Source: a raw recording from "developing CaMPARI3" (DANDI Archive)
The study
CaMPARI is a fluorescent calcium sensor that violet light converts permanently from green to red while calcium is high. It also dims reversibly on binding calcium, opposite in sign to GCaMP. To develop CaMPARI3, the authors expressed CaMPARI1 and candidate variants in mice with viral vectors and compared them by two-photon imaging of living visual cortex.

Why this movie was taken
It is one of many recordings in that comparison. Mouse phpV7-4 (P60, sex not recorded) expressed CaMPARI1 variant 7 from a PHP.N-capsid virus injected retro-orbitally. Visual cortex, 80 µm deep by the recording's name, was imaged at 950 nm during visual stimulation; type and timing are not stored. Left: fluorescence, darker when calcium rises. Right: same area, dimming below each pixel's 85th percentile in this clip, in noise units, shown white. Raw rate 30 Hz, 12 frames averaged, so 0.4 s per frame, 0 to 59.6 s. It is a smoothed, enlarged 172x172 px crop of a 512x512 field, placed using the authors' traces, not at random. Scale not recorded; orientation uncertain. Motion and bleaching are uncorrected; noise, movement, stray light and vessel shadows can also show.

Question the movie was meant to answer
Does this variant's fluorescence change during visual stimulation, and if so where, when and how reversibly?

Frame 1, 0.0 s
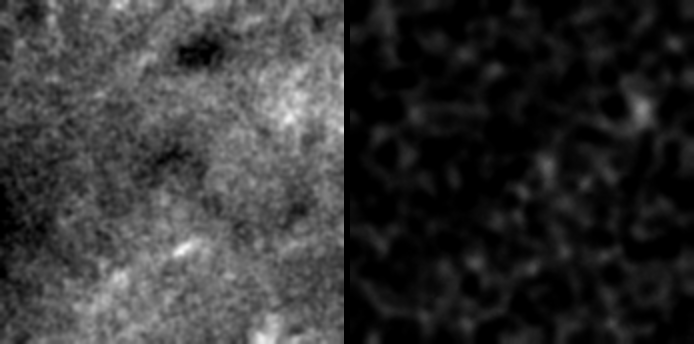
The system is superficial visual cortex, where at 80 µm (probably layer 1) the tissue is mostly neuropil: fine axons, apical tuft dendrites of deeper pyramidal cells, and scattered interneurons and glia. The blood-borne virus has made cells produce CaMPARI1 variant 7, a fluorescent protein fused to calmodulin and a calmodulin-binding peptide. When a neuron fires or receives strong synaptic drive, calcium enters through voltage-gated channels and NMDA receptors, binds the calmodulin and dims the green chromophore. As pumps and exchangers clear the calcium, fluorescence should return. Permanent conversion needs violet light, so this recording tests only the reversible dimming that visual input might evoke.

At this moment a weak mesh of dimming already covers most of the tissue, so many fibres may be slightly below their brightest, low-calcium level. One frame cannot say whether that is calcium, noise or some optical change. Sensor fills a diffuse, grainy neuropil with no clear ring-shaped cell bodies; a short bright process and a few brighter patches probably mark dendrites or cells with more sensor. The dark gaps are probably vessels or unlabelled somata, and their darkness alone does not mean high calcium, because the dimming map shows no matching signal there. The strongest spot lies beside the bright neuropil patch and could be a small local calcium rise, noise or slight movement.

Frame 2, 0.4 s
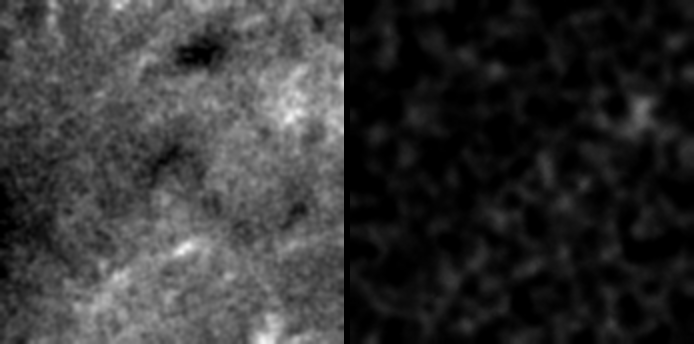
The neuropil holds its weakly dimmed state, with no further calcium rise spreading through it over this 0.4 s. Its overall fluorescence is unchanged, and the mesh on the dimming map persists while many of its faint spots weaken or change shape, as noise would. Either a small, shared calcium load is neither growing nor clearing yet, or the tissue's brightness is set by something other than calcium, such as blood volume above it.

The spot beside the bright neuropil patch persists in the same place but is weaker. That makes pure frame-to-frame noise a little less likely there. A few axons or dendritic branches could be clearing a small calcium load through pumps and exchangers, letting the sensor release calcium and brighten. However, a slight tissue shift at the edge of a bright structure would also leave a fixed, fading spot, so this is not yet a convincing response.

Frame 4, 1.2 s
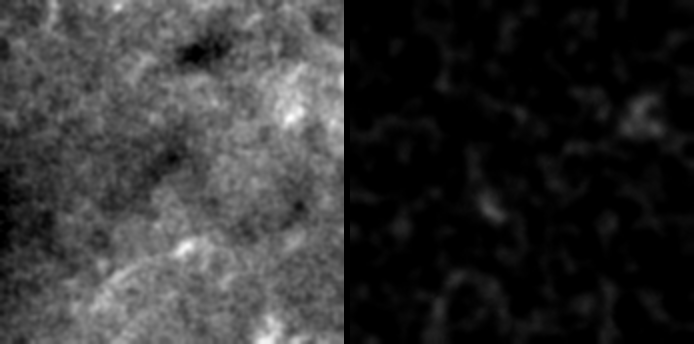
The neuropil is brightening together, as it would if pumps and exchangers were clearing a small calcium load shared by many fibres. Overall fluorescence rises by about 1.4% in 0.8 s and the mesh of dimming thins across most of the area. The opening moments therefore catch the end of a shared dimming. Falling synaptic drive would fit; so would a drop in blood volume or a small change in depth.

One small patch goes the other way: at the lower end of the central dark gap, dimming builds slightly over 0.8 s while its surroundings recover. A few dendritic branches or axons could be taking up calcium there, but the rise is small and the gap's edge lies close by. The tissue drifts sideways by much less than the width of the curved process below, probably a dendrite, axon or vessel-associated structure. That small drift could contribute at such an edge.

The spot beside the bright neuropil patch persists and changes shape. A lingering local calcium load, displacement or a slow baseline difference could each do this.

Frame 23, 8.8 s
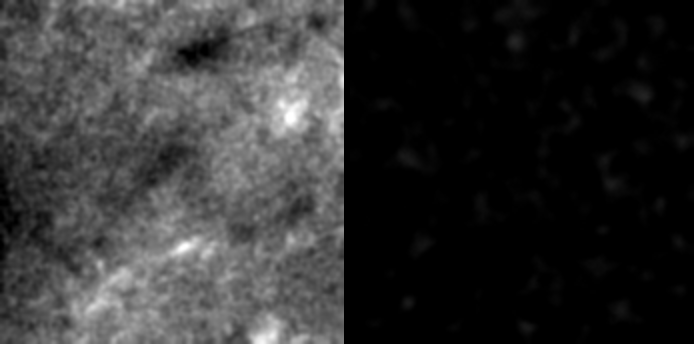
The neuropil completes its recovery into the brightest, lowest-calcium state so far, then dims slightly as a whole. Fluorescence climbs quickly to about 2.8 s and then creeps up until 6.8 s, when it is about 4% above its starting level and the dimming map is almost empty. Pumps and exchangers could be clearing the last of a small, shared calcium load as spontaneous or visual input falls. A fall in blood volume or a return of the tissue to its usual plane would look the same.

From 7.2 to 8.8 s fluorescence falls by about 1.6% across the whole area. The dimming map shows this only as faint, scattered spots, because its reference lies below the brightest level, so the spots understate a change that neighbouring regions share. Weak common input to many fibres could cause it, but so could a small vascular or optical change.

The patch below the central gap has gone, and the spot beside the bright neuropil nearly vanished before faintly returning, so my suggestion of a slow baseline difference there now looks less likely.

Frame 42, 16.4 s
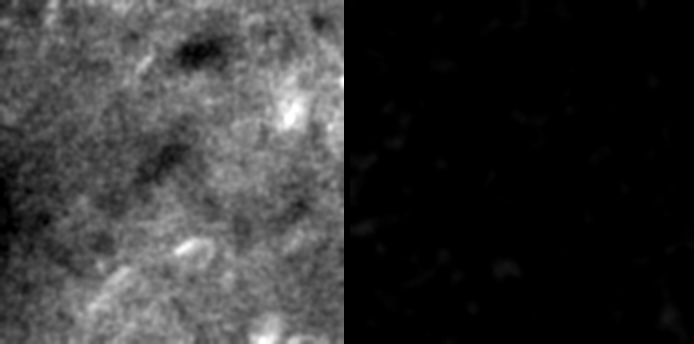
The neuropil holds its slight dimming for about three seconds and then recovers, completing a small shared cycle. Fluorescence stays about 1.6% below its 6.8 s level from 8.4 to 11.6 s, then rises until 14.8 s almost to that level. The slow return would fit pumps and exchangers clearing a small calcium load from many fibres, but a change this weak could equally come from blood volume above the tissue or a small depth drift. The scattered spots on the dimming map trace no dendrite or axon and keep changing place, so individually they are probably noise on top of the shared change.

Fluorescence begins to slip again after 14.8 s and by 16.4 s is down by about 0.7%. Weak dimming appears beside the bright process and along the dark margin on the opposite side from the bright neuropil patch, too faint to call a local response. Nothing so far resembles a convincing response of one structure to visual drive.

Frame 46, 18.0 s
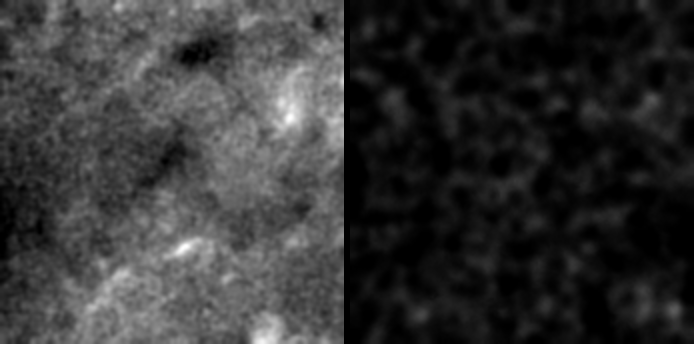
The neuropil dims together, the pattern expected if many axons and dendrites take up calcium at once. Fluorescence falls by about 3% between 16.8 and 18.0 s. On the dimming map this appears as separate spots at 17.2 s that join into a faint mesh across most of the area by 18.0 s. Its steady build-up makes independent noise unlikely, and its breadth suits shared synaptic input better than one active cell. In other mouse visual cortex, neuropil calcium does follow moving gratings and is coherent across the surface (PMC5519560).

The same breadth invites a vascular explanation. In mouse V1 expressing plain GFP, gratings also lower two-photon fluorescence, because changing blood vessels occlude light (PMC12119086). That has the same sign as this sensor's response to calcium. The tissue barely moves sideways, and small changes in the outline of the bright process are no larger than those in featureless neuropil, so the images neither show nor exclude a depth shift.

The bright neuropil patch dims somewhat more than its surroundings. Without stimulus timing, I cannot call any of this visually evoked.

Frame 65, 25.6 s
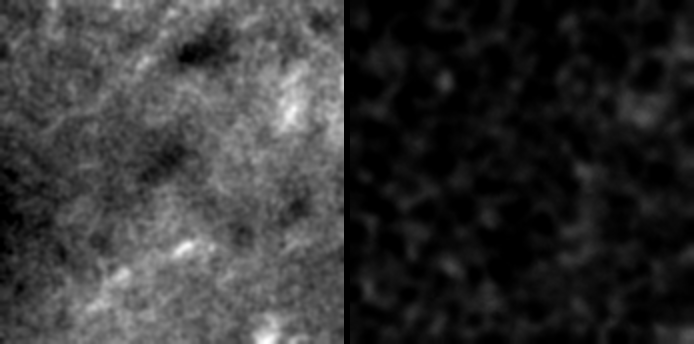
The neuropil goes through two more shared dimmings, as if common input loads many fibres with calcium that is then cleared. The first dip bottoms at 18.4 s and is half recovered by 19.6 s; a second bottoms at 20.8 s, and fluorescence then climbs until 23.2 s. A third bottoms at 24.8 s and is already easing at 25.6 s. Each change is reversible within seconds. Such area-wide swings could reflect brain state or visual drive, but also blood volume, stray light or tissue movement.

One small site on or beside the lower segment of the curved process gives the clearest local event so far. It darkens by about 11% of its recorded brightness between 19.6 and 21.2 s, while the tissue around it falls by only 2–3%, then recovers largely by 22.4 s with its neighbours little changed. A short burst of calcium entry into a dendrite, bouton cluster or small cell part would fit well. A bright object slipping briefly out of the plane is the main rival.

The bright neuropil patch also dims compactly around 20.8–21.6 s, more than the average tissue, and clears more slowly than the mesh.

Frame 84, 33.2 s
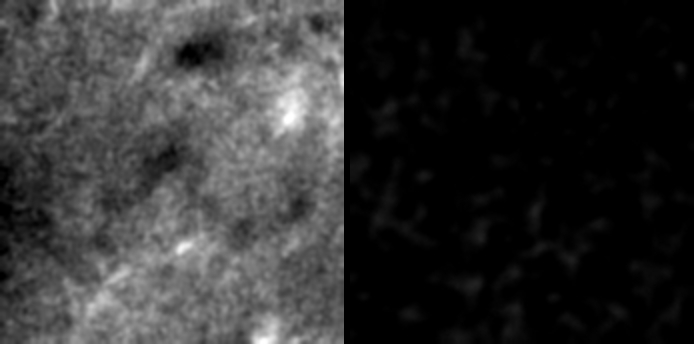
The neuropil returns to a low-calcium state, with one weaker relapse on the way. Fluorescence rises until 27.6 s, dips again across the area with its lowest point at 28.8–29.2 s, then climbs to a steady plateau at 32.4–33.2 s, where little dimming remains. If these swings report calcium, shared input to many fibres falls and rises weakly once more before pumps and exchangers restore rest. Slow changes in blood volume or stray light could produce the same area-wide pattern.

The plateau lies about 2% below the brightest level at 6.8 s, so recovery is not quite complete. Bleaching, a slow drift in depth or a small persistent calcium load could account for that remainder, but not for the faster, reversible dips.

Dimming on the bright neuropil patch and in the tissue below it breaks up by 28.0 s without tracing a lasting dendrite. The troughs near 18.4, 20.8, 24.8 and 29 s are separated by about 2.4 to 4.2 s, and nothing here ties them to a visual stimulus.

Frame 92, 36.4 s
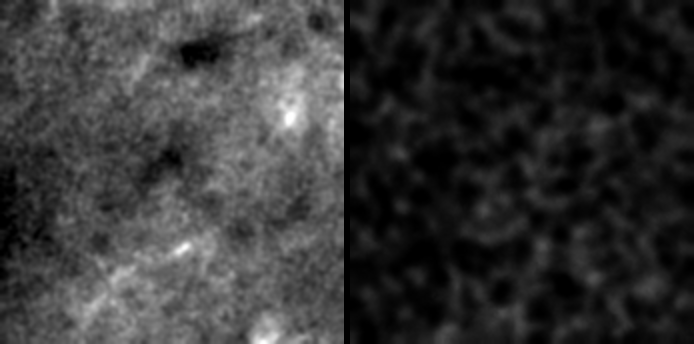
The neuropil leaves its quiet plateau and dims together again, as expected if many axons and dendrites take up calcium within about a second. Fluorescence slips only slightly until 35.2 s, then falls by nearly 3% by 36.4 s. A mesh covers most of the area by 36.0 s and strengthens by 36.4 s, mainly in the tissue between the central gap and the bright neuropil patch and below. It follows no single dendrite or cell, so shared input would fit better than one active neuron.

The onset is about as fast as the one near 17–18 s and faster than most of the recoveries. In other work, calcium sensors often rise quickly and recover slowly, but abrupt movement, a vessel change or a light change could also start this way. The curved process and both gaps hold their lateral positions. Depth movement cannot be judged from their outlines, which vary no more than featureless tissue does.

This episode follows about six quiet seconds, after dips only 2–4 s apart, so no regular rhythm that would suggest repeated stimuli is apparent.

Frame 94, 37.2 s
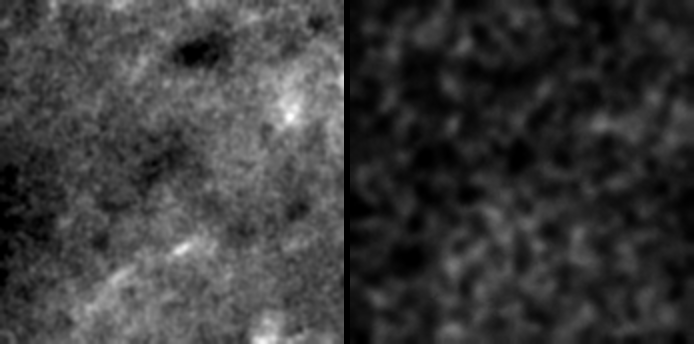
The neuropil's shared dimming deepens, as expected if calcium keeps entering axons and dendrites faster than pumps and exchangers remove it. Fluorescence is now about 4.5% below its 33 s plateau, already lower than in any earlier episode. The mesh strengthens at 36.8 s and again at 37.2 s, most clearly below the central gap and around the curved process, with a weaker band flanking the bright neuropil patch. Several brighter clumps persist across both steps, so independent noise is unlikely. Most of the fall so far came within the first second and a half, and it is now slowing.

The map looks uneven, but brighter tissue reports the same fractional dimming with less noise, so this need not mean stronger input to those fibres. The clumps trace no single dendrite. The tissue hardly shifts sideways. A change in blood volume above the tissue, or an unseen depth change, could produce this breadth with or without calcium.

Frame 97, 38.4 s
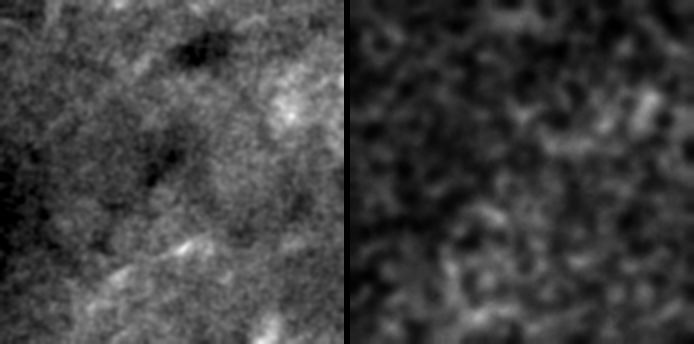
The neuropil keeps dimming, now more than 2 s after onset, and a local event grows on top of it. Fluorescence continues to slide from 37.2 to 38.4 s and is nearly 6% below the 33 s plateau. If this is calcium, entry into these fibres is still outpacing removal by pumps and exchangers.

The bright neuropil patch begins to lose light faster than the tissue around it. Its dimming reaches half its present depth later than the mesh did and grows over 37.6 to 38.4 s into a short streak as the patch loses its compact bright core, and a band joins it from the tissue toward the central gap. Clumps also strengthen just above and below the curved process. Their build-up over successive frames makes pure noise unlikely and could mean stronger input to some fibres.

The curved process does not blur measurably while this happens, so simple defocus of the whole plane is not apparent. A small tilt or local depth change at the patch remains possible, because the patch changes shape as it dims. No recovery has begun.

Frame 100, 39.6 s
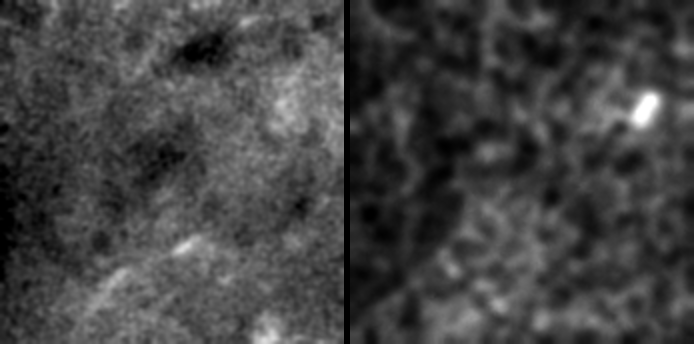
A small structure within the bright neuropil patch, perhaps a dendrite segment or part of a cell, now dims far more than its surroundings. Its signal grows at every step from 38.4 to 39.6 s into the strongest, most compact spot so far, while the patch loses its bright core. The core is about 18% below its recorded brightness at 35 s, against about 6% for the tissue as a whole. The growth over several frames rules out flicker. If this is calcium, sustained firing or local synaptic drive is loading this structure faster than pumps and exchangers can clear it.

The neuropil around it reaches its deepest dimming so far and is still falling, so shared input has not let go either. The signal looks strongest below the central gap and around the curved process. The band toward the central gap breaks up, so it probably was not a fibre carrying activity into the patch.

A depth shift remains a serious rival for the patch: a bright object slipping out of plane would dim just this locally. Recovery with the same shape, while neighbours stay unchanged, would favour calcium.

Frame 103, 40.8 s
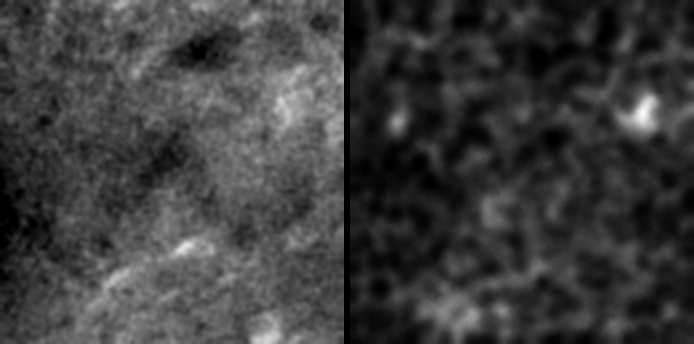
The shared neuropil dimming reaches its deepest point at 40.0 s and then reverses, about 4 s after it began. Fluorescence at the trough is nearly 7% below the 33 s plateau, and about a quarter of that fall is regained by 40.8 s. The small structure in the bright patch stops darkening at about the same time, but it recovers more slowly than its surroundings and is still the strongest signal at 40.8 s. If this is calcium, drive has fallen and pumps and exchangers are clearing the load, with the more heavily loaded structure lagging.

The recovery only partly passes the test I set. The bright process and the gaps show no change in outline beyond noise, which favours a local event, but the compact signal becomes irregular and gains a side arm. A small structure shifting in depth within the patch is therefore not excluded.

A clump below the curved process peaks near 40.0–40.4 s, then fades. A small spot across the field from the patch strengthens by 40.0–40.4 s and persists, so recovery is not uniform.

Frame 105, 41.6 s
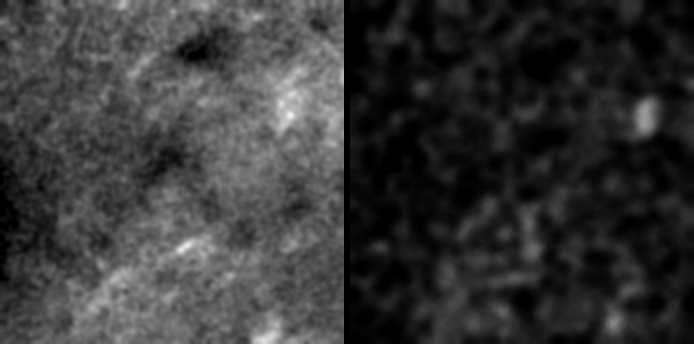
The neuropil continues back toward its low-calcium state, and the small structure in the bright patch recovers with it. About half of the shared fall has been regained by 41.6 s, and the mesh thins at 41.2 s and is faint by 41.6 s. The compact signal loses its side arm, weakens and ends as a small oval that still stands out from its neighbours. If this is calcium, this structure took the larger load and pumps and exchangers need longer to clear the rest. However, the oval lies lower in the patch than the signal did at 39.6 s, at the edge of its brightening core, so a bright structure settling into a slightly different position could also leave it.

Thin bands of dimming lie alongside the curved process more than on it. They are faint, and could be lingering calcium in neighbouring fibres or slight displacement of the process. The spot across the field that I called persistent also fades, so recovery is now nearly general. Nothing ties it to visual input.

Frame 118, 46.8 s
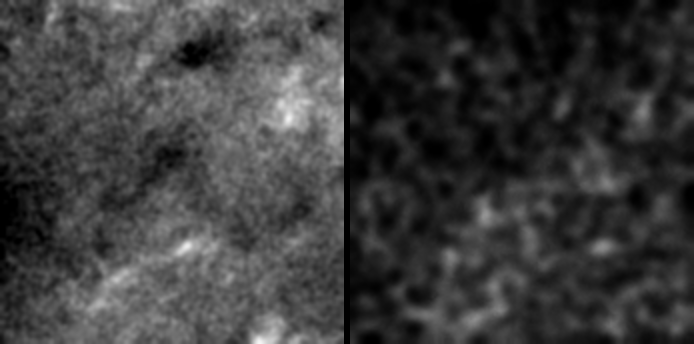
The neuropil recovers only part of the way, then dims again in two steps, as it would if shared input fell briefly and then let calcium entry edge ahead of removal. At its best, 42.4 s, fluorescence has regained about 60% of the large fall, and the compact signal in the bright patch is nearly gone. A first small dip follows by 43.6–44.0 s, a level stretch holds to about 46 s, and a steeper fall begins by 46.8 s. Residual dimming stays clearest below the central gap and around the curved process, while tissue near the upper gap is quieter.

A clump below the central gap and a small spot beyond the curved process's upper end hold position from 46.0 to 46.8 s, so they are not simple flicker and could mark locally stronger drive. A vessel shadow or an unseen depth change could also dim tissue there.

Because fluorescence has not returned to its earlier plateau, part of the mesh now on the map is carried over from the previous episode or from a slow decline, and not all of it is new calcium entry.

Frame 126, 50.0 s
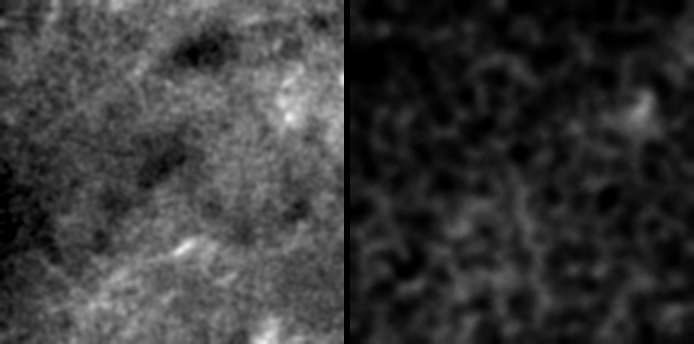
The small structure in the bright neuropil patch dims strongly again, then mostly recovers, as it would if a burst of firing or local synaptic drive loaded it with calcium that pumps and exchangers then cleared. Its signal is weak at 47.2 s, compact by 48.0 s, strongest around 48.4–48.8 s and much fainter by 49.6 s. The patch loses about 8% of its recorded brightness, against about 2% for the surrounding tissue. This repeats the event near 39.6 s within the same patch, so the structure changes reversibly and repeatedly.

The shared neuropil dimming bottoms slightly earlier, at 47.6–48.0 s, and then eases, so the patch peaks 0.4–1.2 s after it. The spot beyond the curved process and a blotch nearer the patch fade by 48.0 s. Dimming is last to thin below the central gap.

Two events in one place could mean a dendrite or cell part with its own extra drive, or one bright object that slips out of plane whenever the tissue shifts. A faint thin line of dimming below the central gap at 49.6–50.0 s could be a fibre or a vessel shadow.

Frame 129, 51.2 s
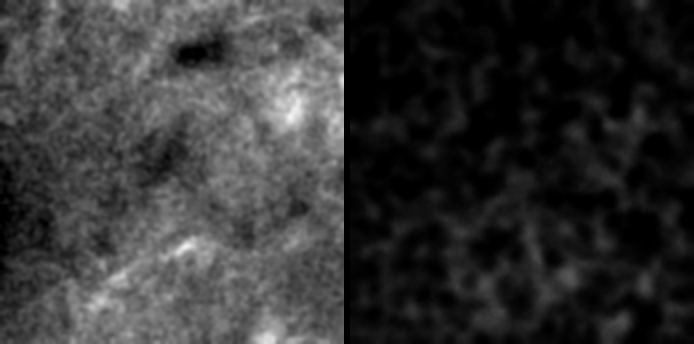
The neuropil brightens steadily, as expected if shared input has fallen and pumps and exchangers are clearing what remains. Fluorescence rises at each step from 50.0 to 51.2 s and passes its level at 42.4 s, though it stays below the quiet plateau at 33 s. The mesh thins first around the upper gap and last below the central gap. The small structure in the bright patch recovers too: its compact signal shrinks through 50.4 s and is only faint, broken spots by 50.8–51.2 s, so its second large dimming also reverses, within about 3 s of its peak.

The thin line of dimming persists but shortens over several frames, which makes flicker unlikely. What remains crosses the bright segment of the curved process and does not follow it. A slightly displaced process, a crossing active fibre or a vessel shadow would each fit. The tissue shows no measurable change in sharpness that would settle the choice, so neither calcium clearance nor a return in depth is proven.

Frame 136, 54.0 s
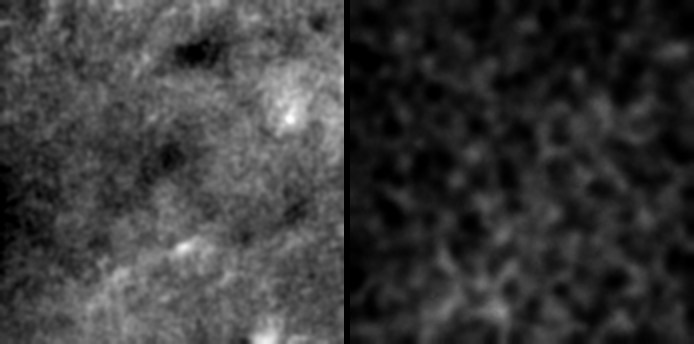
The neuropil reaches another bright interval and then dims together again, as expected if shared input lets calcium enter many axons and dendrites faster than they remove it. Fluorescence peaks at 52.4 s, about 1.5% below the 33 s plateau and 3% below the level at 6.8 s, so each full recovery so far ends a little lower. Bleaching, slow drift or a lasting calcium load could explain that decline. From 52.8 s fluorescence falls, by almost 3% by 54.0 s.

The mesh looks strongest below the curved process, but that tissue already held the last residue before the fall. The new dimming itself spans the whole area, including tissue above the upper gap. A shared cause therefore fits better than activity spreading out from the process.

The small structure in the bright patch keeps its bright core and shows no compact dimming. At its two large events it was slower to develop than the shared dimming, so it may yet follow. A short streak lies beside and parallel to the curved process from 52.8 to 54.0 s; it could be a neighbouring fibre or slight displacement of the process. The link to vision remains untested.

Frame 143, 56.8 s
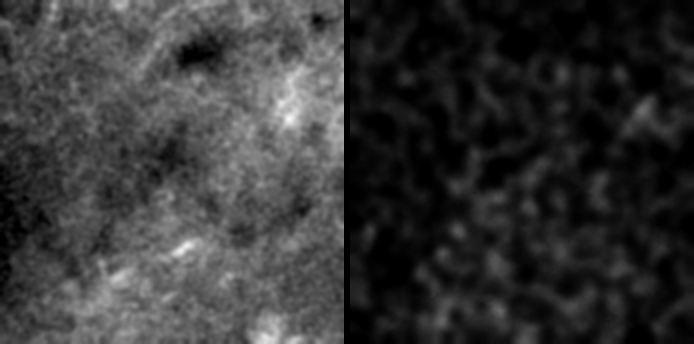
The neuropil passes through the bottom of another shared dimming and recovers part of the way, as expected if shared input briefly loads many axons and dendrites with calcium that pumps and exchangers then clear. Fluorescence is lowest at 54.4–54.8 s, and by 56.8 s it has regained a little over half of the fall from 52.4 s. The mesh begins thinning by 55.2 s and is faint by 56.8 s.

Two clumps below the curved process dim most, and their fixed positions over several frames make flicker unlikely. One fades within about a second of the peak. The other lingers as a short streak and lies near the site on the curved process's lower segment that dimmed so sharply near 21 s. Repeated dimming there could mean a dendrite or bouton group with stronger local drive.

The small structure in the bright patch does not repeat its large compact dimming: the patch dims no more than the surrounding tissue, leaving only a weak triangular signal at its flank from 56.0 s. The lag I anticipated is therefore not confirmed, and this structure seems to join only some shared episodes. Calcium remains unproven as the cause of the cycle.

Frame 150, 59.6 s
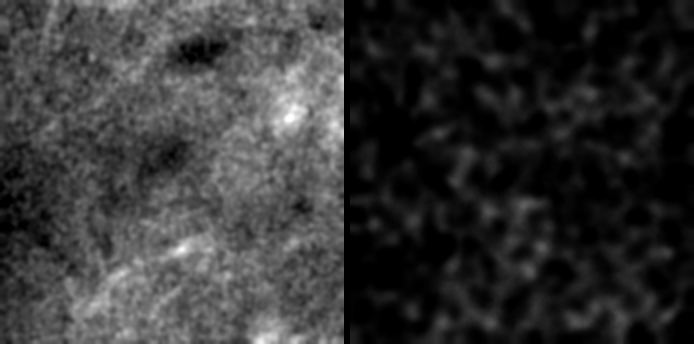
The neuropil goes through one more shared, reversible dimming and ends while still brightening, as small shared input would produce if pumps and exchangers soon cleared it. Fluorescence recovers until 57.2 s, dips to its lowest at 58.4 s, mainly visible below the curved process and on the bright patch, then rises through 59.6 s. The dip is about 1% deep, shallower than the one before it. The final level is about 4% below the brightest point at 6.8 s, so the tissue does not fully return to its early state within the clip.

A small cluster between the central gap and the curved process's bright segment holds its place from 57.6 to 59.6 s, outlasting the mesh. That could be lingering local calcium, but its outline keeps changing.

Over the minute, the tissue dimmed and recovered repeatedly, on top of a slow decline that bleaching or drift could explain. The structures barely moved sideways, and no consistent loss of sharpness accompanied the dips, so simple blurring is not their obvious cause. Without stimulus times or a calcium-insensitive marker, these cycles cannot be assigned to vision, or even confidently to calcium.

